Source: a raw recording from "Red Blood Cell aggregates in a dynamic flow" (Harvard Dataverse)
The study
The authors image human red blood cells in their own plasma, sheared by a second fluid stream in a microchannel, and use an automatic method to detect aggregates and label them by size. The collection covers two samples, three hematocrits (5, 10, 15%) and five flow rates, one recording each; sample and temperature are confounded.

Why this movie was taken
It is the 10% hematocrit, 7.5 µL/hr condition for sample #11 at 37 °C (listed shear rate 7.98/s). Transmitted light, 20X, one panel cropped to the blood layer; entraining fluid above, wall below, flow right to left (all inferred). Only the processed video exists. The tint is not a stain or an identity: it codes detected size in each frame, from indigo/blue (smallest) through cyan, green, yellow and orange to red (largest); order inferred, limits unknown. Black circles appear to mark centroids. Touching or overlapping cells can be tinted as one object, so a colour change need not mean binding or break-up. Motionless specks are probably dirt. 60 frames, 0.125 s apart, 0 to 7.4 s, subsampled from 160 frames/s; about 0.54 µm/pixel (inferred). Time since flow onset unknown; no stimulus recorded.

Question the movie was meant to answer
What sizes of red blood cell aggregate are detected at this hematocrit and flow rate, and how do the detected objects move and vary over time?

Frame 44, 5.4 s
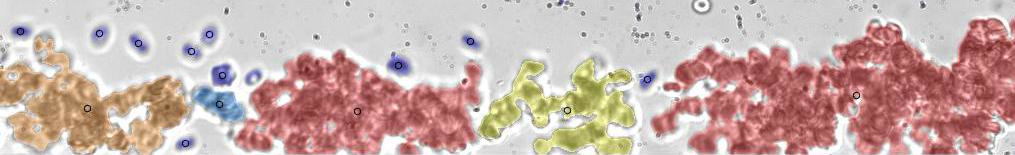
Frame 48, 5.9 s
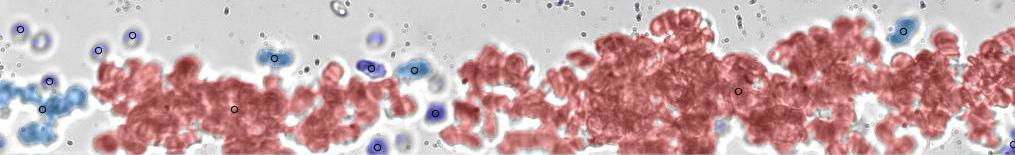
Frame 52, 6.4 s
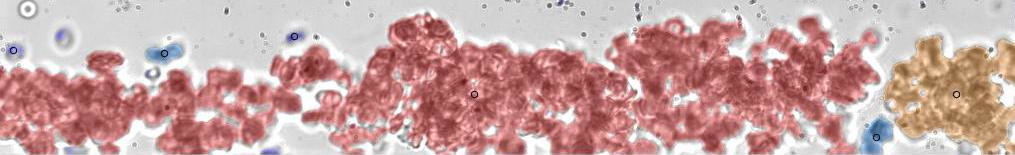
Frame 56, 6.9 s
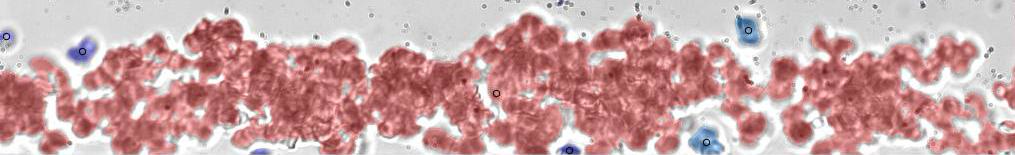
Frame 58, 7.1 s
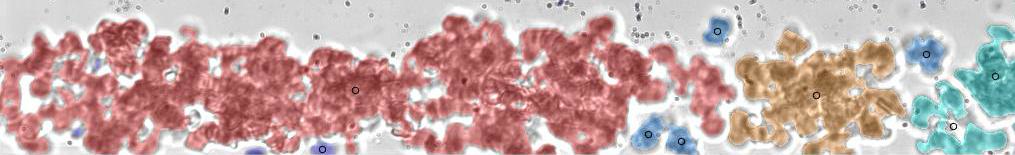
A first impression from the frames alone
Flow weakens in mid-recording, so the nominal shear rate is not constant. Seen: a cell touching nothing slows steadily as it crosses the entraining stream, from about 54 to 39 µm per step according to the notes, while staying at nearly the same height. Wall-side and upper-margin cells also slow, and fixed specks show that the field itself does not move. The largest detected object follows at 6.9 s. Established: lower shear favours red cell aggregation. Inference: the recording may contain an unplanned falling-shear experiment, but the layer thickens at the same time, so increased overlap could also enlarge the detected objects.

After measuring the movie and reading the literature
Supposedly steady blood flow slows during the recording
In a recording listed under one flow rate and one shear rate, most trackable red blood cells and clumps slow to about 60% of their speed in the last 1.5 seconds, so one file mixes several flow conditions, probably because the fluid was delivered unevenly.

First, what is missing. The cause needs full-rate frames with time stamps and a pressure or flow record, and none exists. What follows establishes a change of speed, not its origin.

Red cell aggregation is studied here by giving each recording one shear rate, so it matters whether flow is steady. The reader's key cell is real: it crosses the clear stream alone in frames 42-52, and its step falls from 100.4 to 70.8 px (54 to 38 µm) at constant height once fully in view and with no progressive focus change, while fixed dirt does not move. One cell could have changed depth, so I followed other objects. In the same window 15 of 17 tracks slow; in frames 46-58, 53 of 68 do (upper 19/24, middle 12/16, wall 22/28). Displacement ratios of the same texture patch give 0.72 for frames 42-51, against 0.705 for the lone cell, and 0.59 for frames 46-58. The method recovers known speeds in simple synthetic movies.

Several measurements go against a simple story. Fifteen of 68 tracks do not slow. The heights differ somewhat (0.57, 0.62, 0.55). Median speed near the top does not fall, because objects at different depths enter. In frames 28-40 only 15 of 27 tracks slow, so a continuous decline from frame 28 is uncertain, although early speeding-up is seen (23 of 34 tracks, frames 1-13). The shear proxy falls overall but not smoothly.

The change recurs in two of four other movies: at 5 µL/hr, 63 of 68 tracks slow in frames 14-30; at 10 µL/hr, 30 of 41 slow in frames 46-58. At 20 and 35 µL/hr there are too few tracks.

Uneven delivery is the best explanation: 100 µL syringes on a syringe pump at a few µL/hr, where oscillation is known. That is inference. Uneven frame timing in the excerpted video would look alike, blood resistance cannot be separated, and late layer thickening may contribute.

The biological extension fails. The largest tinted object does peak at frame 56 and size is anticorrelated with speed here (rho -0.64), but the sign reverses at 5 and 20 µL/hr (+0.82, +0.61), and size follows tinted area. Projection through a deep channel and merged tints can produce such peaks.

The companion paper, PMC6053157, describes constant shear and steady flow and averages over time; its Fig 3b caption mentions velocity RMS, which may contain the fluctuation. The linked 2017 paper could not be read. What is left as new is a caution: attach a speed to each frame of these files. It is not new biology.

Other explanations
1. Lone cell changed depth or approached the layer (about 3% as the explanation): y and focus constant, and 15 of 17 other tracks slow in the same window. Depth does matter when comparing DIFFERENT cells: at frame 42 it moves 100 px per step while blurred margin cells move about 20-25 px.
2. Layer thickening alone (about 5%): height does not follow speed here (rho -0.06), and in Q5 the layer thins while speed falls. Against me: in the late window alone the layer does thicken (top edge rises from about 57 to 42 px), so a shift in flow split could contribute.
3. Uneven frame timing (about 7%): scales all heights together and cannot be excluded from an excerpt of every 20th frame. 1200 frames at 160/s give exactly 60 frames, and smooth drift this large is unlikely.
4. Blood resistance or clumps throttling flow (about 12%): not separable without pressure data.
5. Tracker artefact or selection (about 3%): control recovered exactly, but it had no tumbling, overlap or loss of fast objects, and real tracks favour slower, coherent clumps.

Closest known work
Nearest opened: PMC6053157 (same lab, sample, condition; treats flow as steady). Left as new: only that speed changes within 3 of 5 of these public recordings.
PMC7231304 (opened): syringe pumps pulse at low rates; same kind of cause, no blood aggregates.
PMC10007838 (opened, passages): syringe-pump oscillation from motor and lead screw, 8-20x larger uncertainty than pressure control; cites Li 2014 and Zeng 2015 (Lab Chip), not opened. No cells sized.
PMC7281095 (abstract only): air compliance used against syringe-pump instability in blood measurements.
PMC9958583, PMC13418247 (abstracts only): deliberate pulsatile delivery; here unplanned.
PMC4545193 (JoVE 2015, rig paper): not in the open collection.

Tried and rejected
Row-band cross-correlation: mixes cells at different depths; replaced by same-patch ratios and 5-frame tracks. First size measure split red objects at the hue wrap; redone. Lags of 0-1.5 s between speed and largest object: no consistent sign across movies. Period: too few cycles. Q20 and Q35: too few tracks. My first draft's claim that cells at every height slow alike was narrowed: 53 of 68 tracks, and factors differ somewhat by height. Continuous fall from frame 28 downgraded (15 of 27 tracks).

